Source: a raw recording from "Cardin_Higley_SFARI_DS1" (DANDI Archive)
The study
MeCP2 regulates gene expression; its loss causes Rett syndrome and its excess MECP2 duplication syndrome. The collection compares large-scale neocortical activity in awake, head-fixed control, MeCP2 knock-down and MeCP2 overexpression (CRISPR) mice.

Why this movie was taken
It is one of many recordings, from the overexpression group, and was not chosen for what it shows. Widefield view of the dorsal neocortex, both hemispheres from above; it may be rotated or mirrored. GCaMP brightens with pooled activity of many cells per pixel; the authors corrected for blood flow. Left: fluorescence, fixed contrast. Right: dF/F against each pixel's clip mean, smoothed, black -2.8% to white +4.1%; dim and noisy pixels are damped. Midline and rear-vein changes are likely residual blood signal; mottling is noise. 200 frames, 0 to 59.7 s, about 0.3 s apart, each averaging 3 raw frames (10 Hz); only every 4th image line used, then interpolated. No motion or bleaching correction was added. No scale or listed stimulus. Wheel running was mainly about 2-10 s (2-s means up to 14 cm/s), then near zero; face movement was highest in the first 10 s (34-65), then mostly 19-34.

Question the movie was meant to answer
How does activity across the dorsal cortex vary in space and time, and does it relate to running or face movement?

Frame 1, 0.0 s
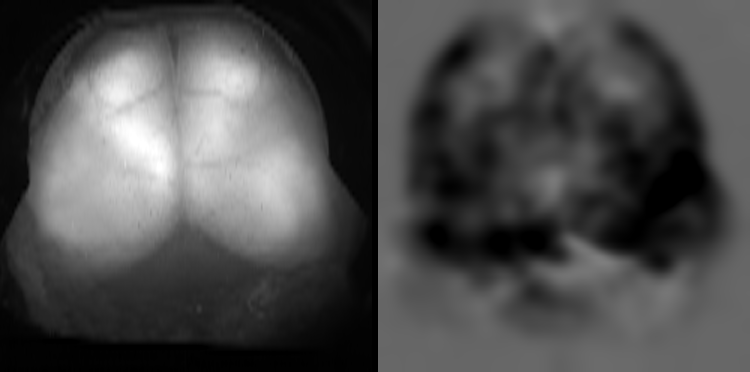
The two hemispheres of an awake mouse's neocortex lie on either side of the midline, frontal cortex at the narrower end and visual and retrosplenial areas toward the rear, where the hemispheres diverge. Each pixel pools GCaMP calcium signal from many cell bodies, dendrites and axons, so it reports population activity rather than single spikes. Thalamic input, corticocortical and callosal connections normally make activity patterned and often bilateral, while cholinergic and noradrenergic arousal systems shift it as the animal moves. MeCP2 overexpression could alter this balance by changing neuronal gene expression, but one animal cannot show that. The recording asks whether cortical activity follows running and face movement.

At the start, most of the cortex sits below its own one-minute average, most deeply in the posterolateral cortex of one hemisphere and along the posterior margin of the other; medial and some frontal cortex lie nearer the mean. The main running bout has yet to begin. Face movement is high over the first 2 s, but that average cannot say whether the face was moving at this instant, so the low cannot be set against it. This may be a brief trough in spontaneous activity. The raw brightness differences mostly reflect indicator expression and optics, and the pale band behind the cortex is probably residual blood signal.

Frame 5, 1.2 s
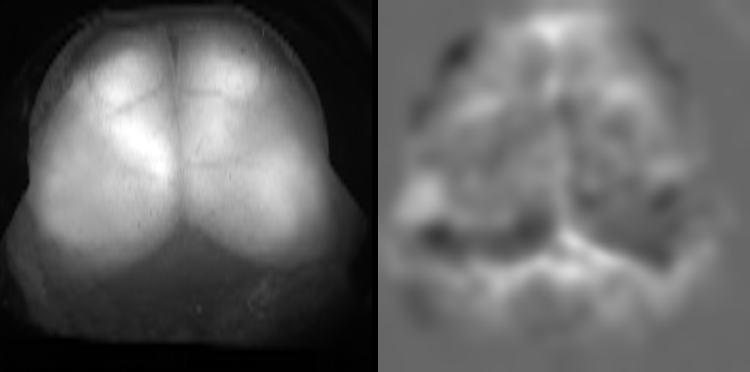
The cortex climbs out of its initial trough within about a second, from about 1.5% below its mean to 0.7% above, consistent with a widespread rise in population activity before the main running bout. Both hemispheres recover together, including the deeply depressed posterolateral cortex, but not evenly: paired frontal patches, probably motor cortex, are clearly above their mean by 0.9 s, while the posterior margins lag and remain below it. By 1.2 s most of the cortex is near or slightly above its mean, and a posterolateral patch stands out in the hemisphere opposite the deepest trough.

This supports the earlier idea of a brief trough. In other mice, cholinergic and noradrenergic axons in cortex become more active before walking begins, and face and whisker movement often precedes it (PMC10238096). Such input or motor preparation could explain the frontal lead; neither cause is shown here. The midline and rear veins brighten at the end, so residual blood signal may contribute to the rise.

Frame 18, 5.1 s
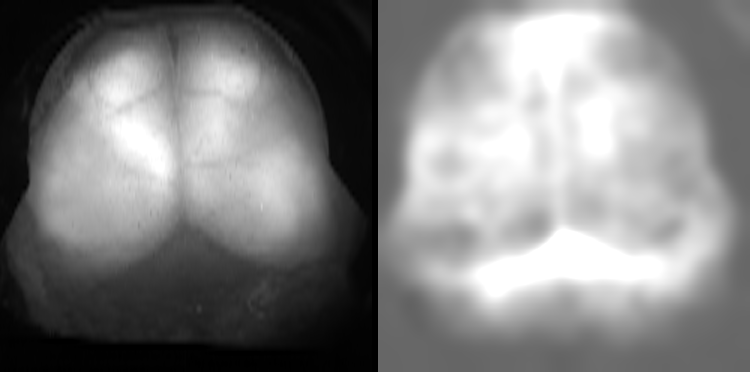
The cortex swings from a widespread low to a widespread high as the mouse begins to run. Medial cortex is raised at 1.8 s, then lateral frontal cortex falls, and by 3.0-4.5 s most of both hemispheres has sunk about 1% below the mean, with medial posterior cortex somewhat spared. Wheel speed averages only 2 cm/s over 2-4 s and 10 cm/s over 4-6 s, so much of this low precedes real running. Within the next 0.6 s almost the whole cortex rises to about 3% above its mean, strongest in paired medial patches that may include hindlimb and trunk sensorimotor areas; the posterior margins rise less.

So fast and so bilateral a rise fits synchronous recruitment by arousal systems, thalamus and movement-related feedback, perhaps around running onset, though 2-s wheel averages cannot time the onset against it. Suppressed firing or incompletely corrected vasodilation could explain the preceding low. The rear vein is already bright during that low, so it does not simply copy the cortex, but its saturation with the anterior midline, and the brightening behind the cortex, suggest that blood signal or scattered light adds to the surge. The earlier rise has faded by 2.7 s.

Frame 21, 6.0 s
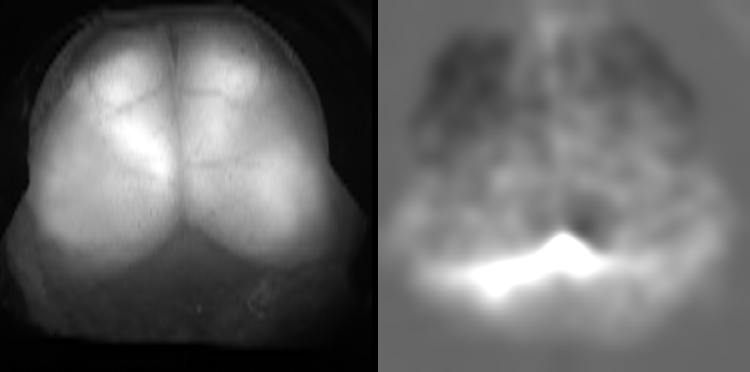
The widespread surge collapses within 0.9 s while the mouse is still in its running period, so this looks like a brief population burst rather than a plateau sustained by locomotion. Activity falls from front to back: frontal cortex dims first, while paired medial, probably sensorimotor, patches remain high at 5.4 s. By 5.7 s frontal cortex is well below the rest, and by 6.0 s lateral frontal cortex in both hemispheres is below its mean, with posterior cortex still about 1% above.

GCaMP clears over hundreds of milliseconds, so firing probably fell soon after the peak, through local inhibition or waning thalamic and arousal drive. Regional differences in timing could come from different inputs, without a travelling wave.

The rear vein dims at 5.4 s, when medial cortex is still high, then brightens again as cortex falls. This mismatch argues against venous signal alone driving the surge. The dark spot beside it, over retrosplenial cortex, is probably vascular, since the brain shows no measurable sideways shift.

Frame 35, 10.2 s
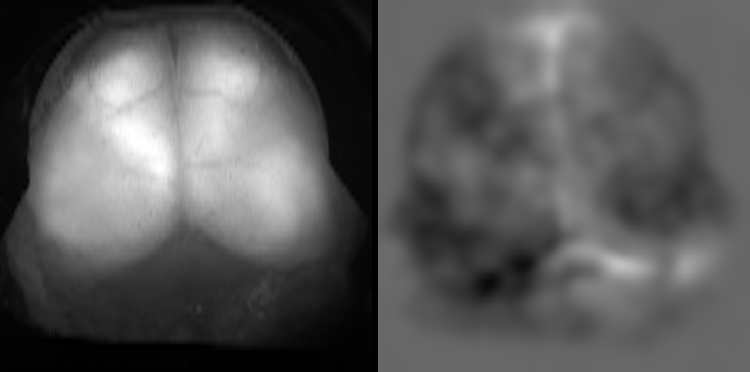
The running cortex rises a second time: after a dip at 6.3 s its average stays above the mean from 6.6 to 9.6 s and climbs to a widespread peak of about 2.3% at 9.0-9.3 s, smaller than at 5.1 s but again in both hemispheres. On the way up, central and posterior areas are moderately raised with brief peaks at 6.9 and 8.4 s, while lateral frontal cortex stays near or below its mean until 8.1 s. At 8.7 s posterior cortex, probably visual areas, is raised on both sides. By 9.3 s frontal, central and lateral cortex have joined, and the whole cortex then falls, posterior areas fastest, to slightly below the mean by 10.2 s.

Sustained running therefore goes with raised but uneven activity, as arousal drive and movement feedback could produce. The final drop comes as running ends, so their waning could explain it, although similar lows occurred earlier. The rear vein is saturated through 9.3 s and loses most of its excess by 9.6 s, and one posterior margin darkens while cortex is still at its peak. Residual blood signal may therefore add to the posterior rise and to that dark margin.

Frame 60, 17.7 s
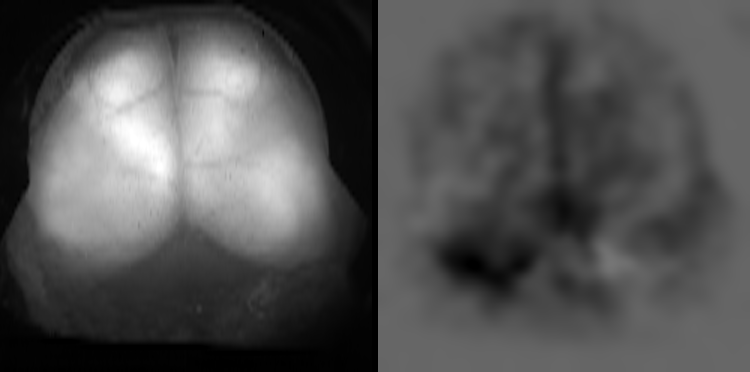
With running over and the face quieter, the cortex settles into a lower state but keeps fluctuating, consistent with weaker arousal drive and movement feedback on top of spontaneous activity. Both hemispheres sink to about 1.4% below the mean at 12.0 s, jump back to it within 0.3 s, and are low again by 12.6 s. At 13.8-14.1 s posterior cortex, probably visual and nearby association areas, reaches or slightly passes its mean on both sides while central and frontal cortex stay about 1% low; by 14.4 s most of the cortex has joined in a brief modest rise. This posterior lead could reflect shared thalamic or callosal input, and shows that posterior activity can rise without running. The rise is gone by 15.0 s; a widespread low follows at 16.5-16.8 s and has partly lifted by 17.7 s.

The midline shifts from bright to dark after running, probably a slow residual blood change that may deepen the apparent low. The rear vein saturates dark at 12.0 s and is bright at 12.3 and 14.4 s, so blood signal probably exaggerates those swings. One posterior margin is repeatedly dark while the vein beside the opposite hemisphere is bright, which suggests vascular change rather than one-sided silencing of visual cortex.

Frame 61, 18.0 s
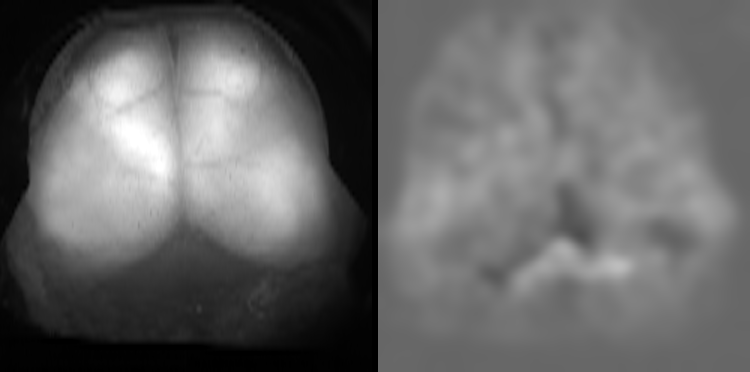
The cortex swings from below to slightly above its mean within a single 0.3 s step, in both hemispheres and from frontal to posterolateral areas, with the mouse no longer running. Such a broad rise fits a brief, synchronous increase in population firing, probably driven by shared thalamic or arousal input and spread by callosal and corticocortical connections. GCaMP rises fast enough to report this. The rise is fairly even and weaker than the surge at 5.1 s, so a widespread upswing does not require locomotion; a small facial movement could still accompany it.

Vessel-driven blood flow changes usually build over a second or more, and the brain shows no measurable sideways shift in this step. Tissue behind the cortex brightens too, however, so scattered light or a correction residue shared by the whole field may inflate the rise. The largest recovery is at the dark posterior margin, as the rear vein brightens on both sides of the midline, so that part is doubtful as neural activity. The earlier pairing of a dark margin with a bright vein fades. Most retrosplenial cortex recovers with the rest, leaving only a small dark patch beside the vein, possibly vascular.

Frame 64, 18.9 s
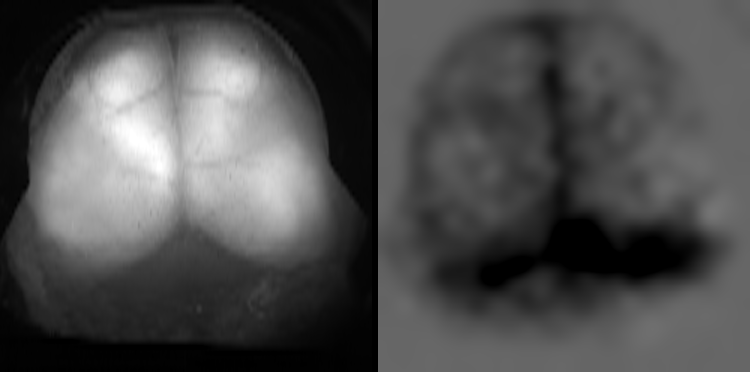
The brief synchronous upswing ends within a second while the mouse is not running, so the cortex again fails to hold a raised state. Frontal and central cortex stay slightly above their mean at 18.3 s, drop to about or just below it by 18.6 s, and are moderately low in both hemispheres by 18.9 s. Waning shared thalamic or arousal drive, with GCaMP clearing after firing falls, could explain this modest decline.

The far deeper loss at the rear is probably not mainly neuronal silencing. It starts along both posterior margins at 18.3 s, forms dark patches by 18.6 s, then joins across the rear vein and extends along the midline, where the large venous sinuses run. Tissue behind the cortex darkens too, while one posterolateral edge stays relatively bright. Imperfectly corrected blood signal fits that layout, and the brain does not measurably shift sideways, so blood may exaggerate the cortical low. The apparent back-to-front order is therefore weak evidence for a neural wave.

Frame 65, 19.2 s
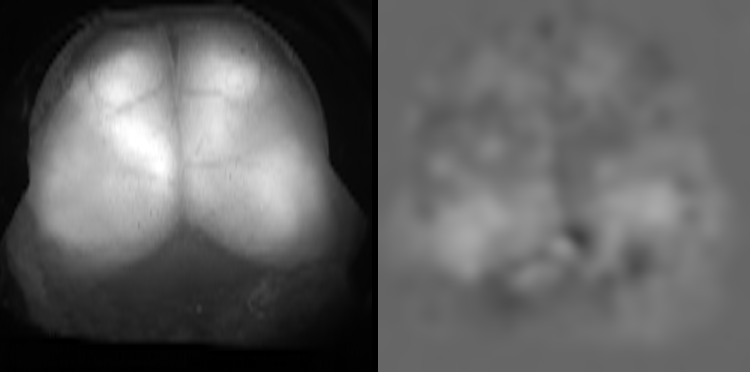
The cortex recovers to about its mean within 0.3 s, and posterior cortex, probably visual and nearby association areas, rises about 1% above it in both hemispheres. Frontal and central cortex regain only what they had just lost, while medial cortex in one hemisphere stays near or slightly below its mean. The paired posterior patches resemble those at 13.8 s and lie in front of the margin that had gone dark, so shared thalamic or callosal drive could be raising activity there without running.

The rear loss vanishes almost completely in the same step, along both margins and the midline. Blood volume rarely reverses that fast, yet the brain shows no sideways shift large enough to cause it, so its origin stays open; a brief error in the blood correction over large vessels is one guess. The small bright-dark pair left at the rear vein marks the vessel edges. Tissue behind the cortex recovers in the same step, and in widefield imaging light from one source can spread over 3-4 mm (PMC7647397), so part of the whole-cortex recovery may not be renewed firing.

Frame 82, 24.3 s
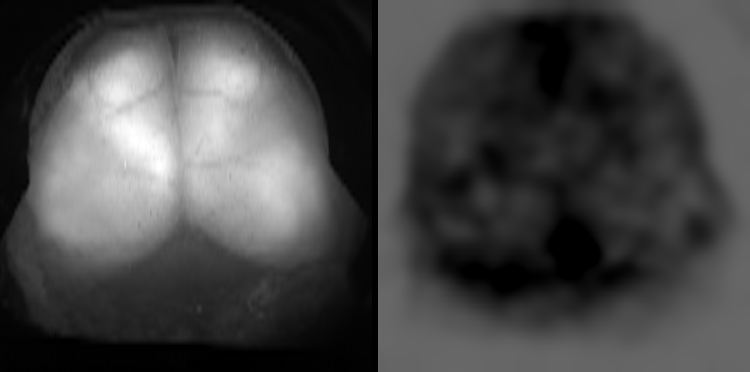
The cortex, with the mouse not running, alternates between low and raised states, then ends in a deep low across both hemispheres. The paired posterior rise is nearly gone by 20.1 s, having lasted under a second. Most areas are below their mean at 21.0 s, then rise through 21.6 s to a bilateral peak of about 1.2% at 21.9 s, strongest in posterior and posterolateral cortex, another upswing without running. Activity then ebbs, with moderate lows at 23.1-23.4 s before a steeper fall to about 1.8% below the mean by 24.3 s.

Such a shared fall could reflect cells across the cortex receiving less thalamic and arousal drive and firing less together, as in quiet wakefulness in other mice. Not all of it need be neural, because the anterior midline and rear vein, which saturated bright in the 5.1 s surge, now saturate dark, along with the posterior margins. Residual blood signal probably deepens the low. Yet the rear vein stayed below its mean at 21.6-21.9 s while cortex was raised, so the venous signal does not simply set the cortical one.

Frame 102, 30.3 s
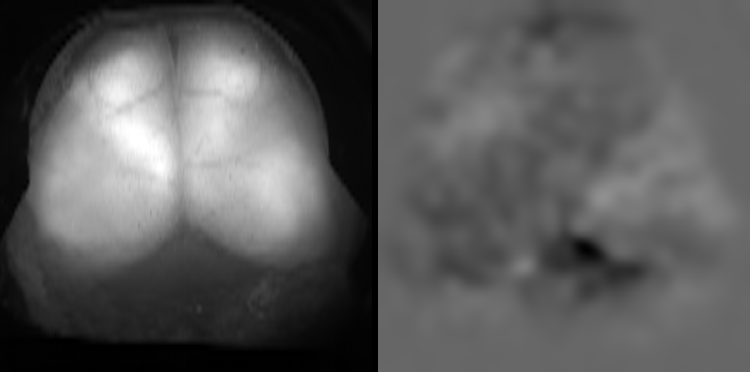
The cortex climbs out of the deep low without running, but regions recover in different orders rather than in one synchronous upswing. The low holds until 24.9 s and about half of it is regained by 25.2 s, when most areas still sit below their mean. At 25.8-26.4 s frontal and medial cortex remain low while posterolateral cortex is nearer its mean; by 27.3 s this reverses, with frontal cortex recovering as posterior cortex dips. Changing local and thalamic inputs in quiet wakefulness could produce such shifts, though one exchange does not establish a travelling wave.

From 28.2 s posterior and lateral cortex in one hemisphere, probably visual and association areas, rises modestly above its mean in brief episodes, at 28.2-28.5 s and again by 30.3 s, lapsing between them. A frontal patch in the same hemisphere brightens at 29.1 s, and by 30.3 s lateral frontal cortex of the other hemisphere is raised too. Activity is therefore less bilateral than in earlier upswings. The rear vein stays strongly dark throughout and its dark margin changes sides, so blood signal may add to the asymmetry. The anterior midline has partly recovered, so fading blood signal may also contribute to the climb.

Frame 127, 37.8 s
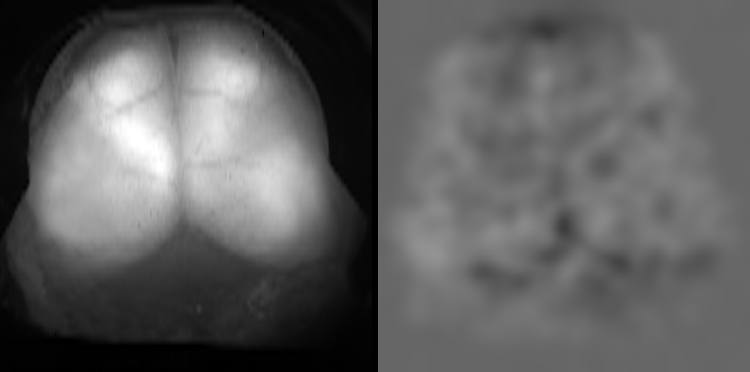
The cortex regains a bilateral rise without running, then falls back into shallow, shifting fluctuations. At 31.5 s most areas are above their mean, strongest in posterolateral cortex of both hemispheres, possibly higher visual and auditory areas, with medial frontal cortex left near its mean. The one-sided posterior rise at 30.3 s may therefore have been the uneven start of this event, rather than lasting asymmetry. Within 0.9 s the pattern reverses: at 32.4-32.7 s paired posterolateral patches lie below their mean while medial cortex is near or slightly above it. Shared thalamic or callosal drive followed by local inhibition could produce this reversal.

A modest widespread low follows at 34.2-34.5 s, then a small rise at 35.7-36.0 s, greatest in lateral frontal cortex, a mainly medial and central dip at 36.6-37.2 s that spares lateral frontal cortex, and recovery by 37.8 s. This suits loosely synchronized activity in quiet wakefulness. The rear vein is dark during both the 31.5 s rise and the 34.2 s low, so it does not set the cortical signal. The very dark posterior margins at 34.2 s and dark midline at 36.6 s are probably blood signal.

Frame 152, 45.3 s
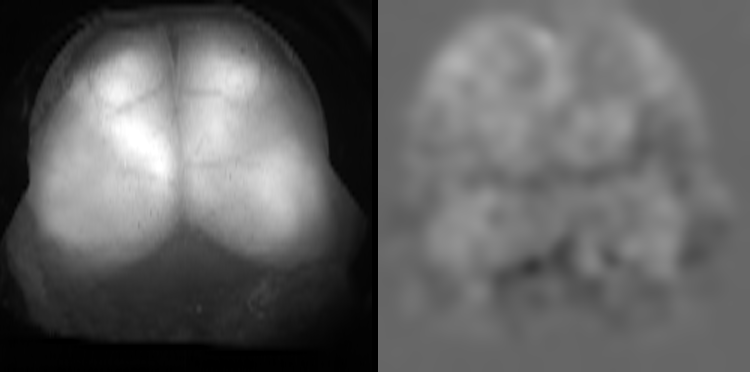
The cortex builds its broadest rise since running stopped, in two pulses, after a small rise at 39.6 s and a modest low at 40.2-40.5 s. Activity passes the mean by 41.1 s, lateral areas slightly ahead, and by 42.3 s nearly the whole cortex is about 1.7% above it, strongest in paired central patches, probably sensorimotor cortex. At 42.6-42.9 s central and frontal areas fall back while posterolateral cortex, probably visual and nearby association areas, stays raised in both hemispheres. A second, equal pulse peaks at 43.8-44.1 s, again strongest centrally. Posterolateral cortex therefore outlasts the first pulse rather than leading the rise. Shared thalamic or arousal drive, spread by callosal and corticocortical connections, could recruit regions this way. Face movement over 42-44 s is higher than in the preceding half-minute, and the wheel turns slightly (about 2 cm/s), so a small movement may accompany the rise.

The rear vein is bright at 42.3 s but very dark at 42.6-42.9 s while cortex stays raised, so the two again do not share one signal, though the bright midline at 44.1 s suggests some blood contribution. By 45.3 s the rise has weakened, leaving frontal, central and posterior patches modestly raised. The band near the mean between them may mark an areal boundary, but it lies close to transverse vessels and could be vascular.

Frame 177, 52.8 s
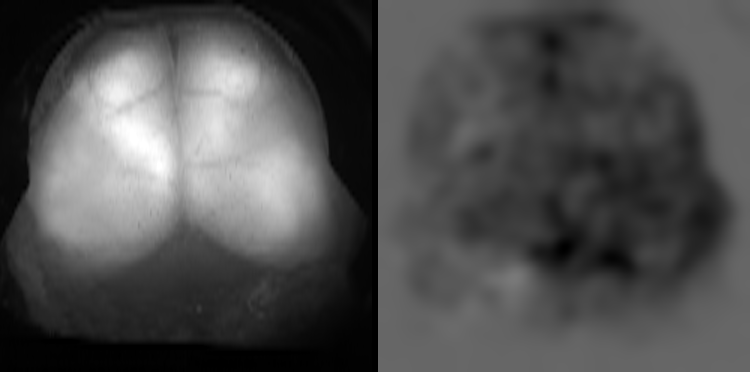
The cortex falls from the earlier rise, surges again without running, then drops into a widespread low. After a brief dip at 45.9 s, lateral frontal cortex rises afresh in both hemispheres at 46.2-46.5 s and most areas follow by 46.8-47.1 s; by 47.7 s the cortex is back near its mean, with medial and posterior areas slightly below. From 48.9 to 49.8 s nearly the whole cortex is raised by about 1.5-1.8%, as strongly as at 44.1 s, especially in central and posterolateral areas. Shared arousal or thalamic drive could recruit both hemispheres this way. Face movement over 48-50 s is the highest since the first 10 s, so a facial movement may accompany it.

Posterolateral cortex declines first: it is falling by 49.8 s, and at 50.4 s posterior cortex is well below frontal and central areas, the reverse of the front-first collapse after 5.1 s. Most cortex is nearing its mean by 51.6 s and about 1% below it by 52.8 s, more deeply in one hemisphere.

The rear vein peaks with the cortex at 49.5 s, darkens for one step at 50.1 s, then stays bright as cortex fades, before darkening with the anterior midline during the low. Blood signal may therefore exaggerate that low and its asymmetry. The narrow band near the transverse vessels is still visible at 46.2-46.5 s; a shorter streak at 50.4 s lies at a different level, so its origin stays open.

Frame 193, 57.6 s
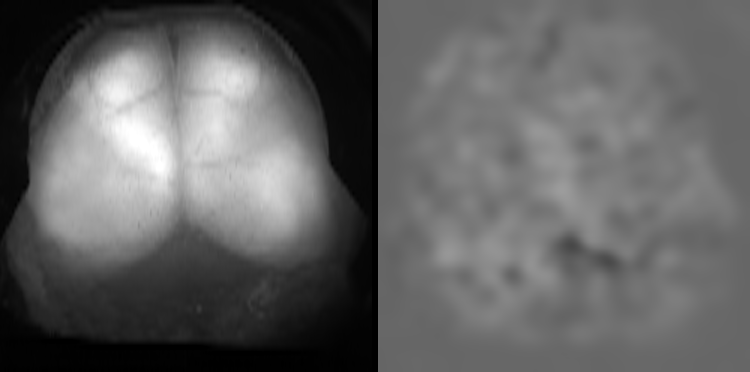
The cortex cycles through two lows and two recoveries in under five seconds without running, as loosely synchronized activity in quiet wakefulness might. Frontal and lateral areas lead the first recovery: by 53.7 s lateral frontal cortex is about at its mean while central and posterior cortex is still low. By 54.3 s lateral frontal cortex is raised in both hemispheres, more strongly in one. These areas probably include orofacial motor and sensory cortex, but face movement averages among its lowest values of the minute over 54-56 s, which gives no support to a facial movement as the cause. The rise fades by 55.2 s, and a widespread low follows at 56.1-56.7 s, deepest at 56.4 s. By 57.6 s most of both hemispheres is slightly above its mean, more evenly than before, which fits shared thalamic or arousal drive.

The rear vein darkens strongly with this second low and largely recovers with the cortex, so residual blood signal may exaggerate both changes. The second low is nearly equal in the two hemispheres, unlike that at 52.8 s, arguing against lasting one-sided suppression.

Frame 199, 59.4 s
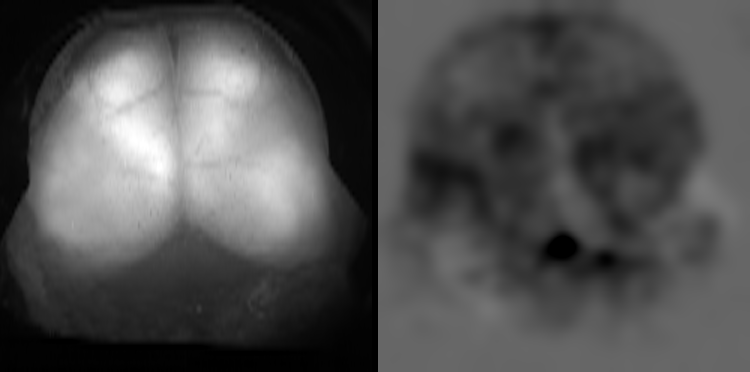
The cortex runs one more cycle without running: posterior areas rise first, central cortex joins, and a widespread low follows. At 57.9 s posterior cortex, probably visual and nearby association areas, is about 1% up in both hemispheres while frontal cortex stays near its mean. The rise strengthens at 58.2 s, most at one posterior margin, and by 58.5 s medial and central cortex match it. This resembles the posterior lead at 13.8-14.4 s, but not the rise at 42.3 s, when central cortex was strongest. Corticocortical spread or staggered thalamic input could produce it.

Activity fades by 58.8 s, lasting longest at that posterior margin. Central and lateral cortex fall below the mean first, at 59.1 s, and by 59.4 s most cortex is about 1.3% low, deepest in paired central patches, probably sensorimotor, and one lateral band, while the posterior margins and a strip beside the midline are less affected. Waning shared drive or local inhibition could explain this. The rear vein keeps a dark edge during the rise and saturates dark as cortex falls, so blood signal may deepen the low, but regionally uneven loss suggests more than one uniform artefact.

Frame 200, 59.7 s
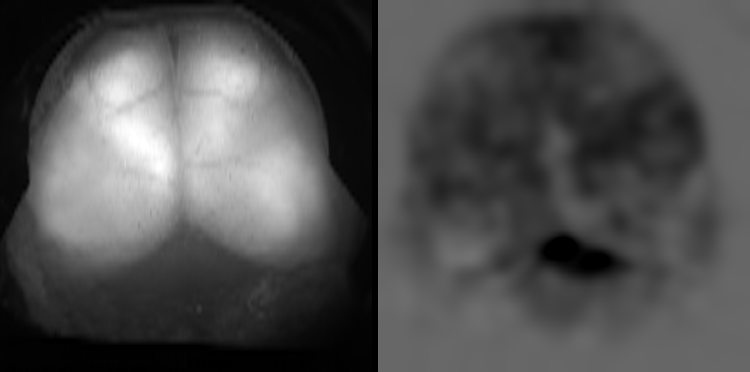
The cortex stays in its widespread low as the recording ends, no deeper on average, and the low now reaches further forward: frontal cortex, less affected 0.3 s earlier, sinks to about 1.4% below its mean in both hemispheres, while posterior cortex is less low, at about 1% below. With the mouse not running, waning shared thalamic or arousal drive could lower firing this broadly, and GCaMP's slow decay would smooth the decline.

The focal central patch and lateral band in one hemisphere break up into a more even low, so noise may have shaped those outlines. The rear vein's dark area widens across the midline, so residual blood signal may still contribute.

Over the minute, large bilateral rises and falls occur both with and without running, although the two strongest rises, at 5.1 and 9.3 s, fall within the running period. The largest rises after running, around 43 and 49 s, come in the 2-s periods with the most face movement after the first 10 s, so facial movement may contribute, but such coarse averages cannot test its timing, or any MeCP2 effect.

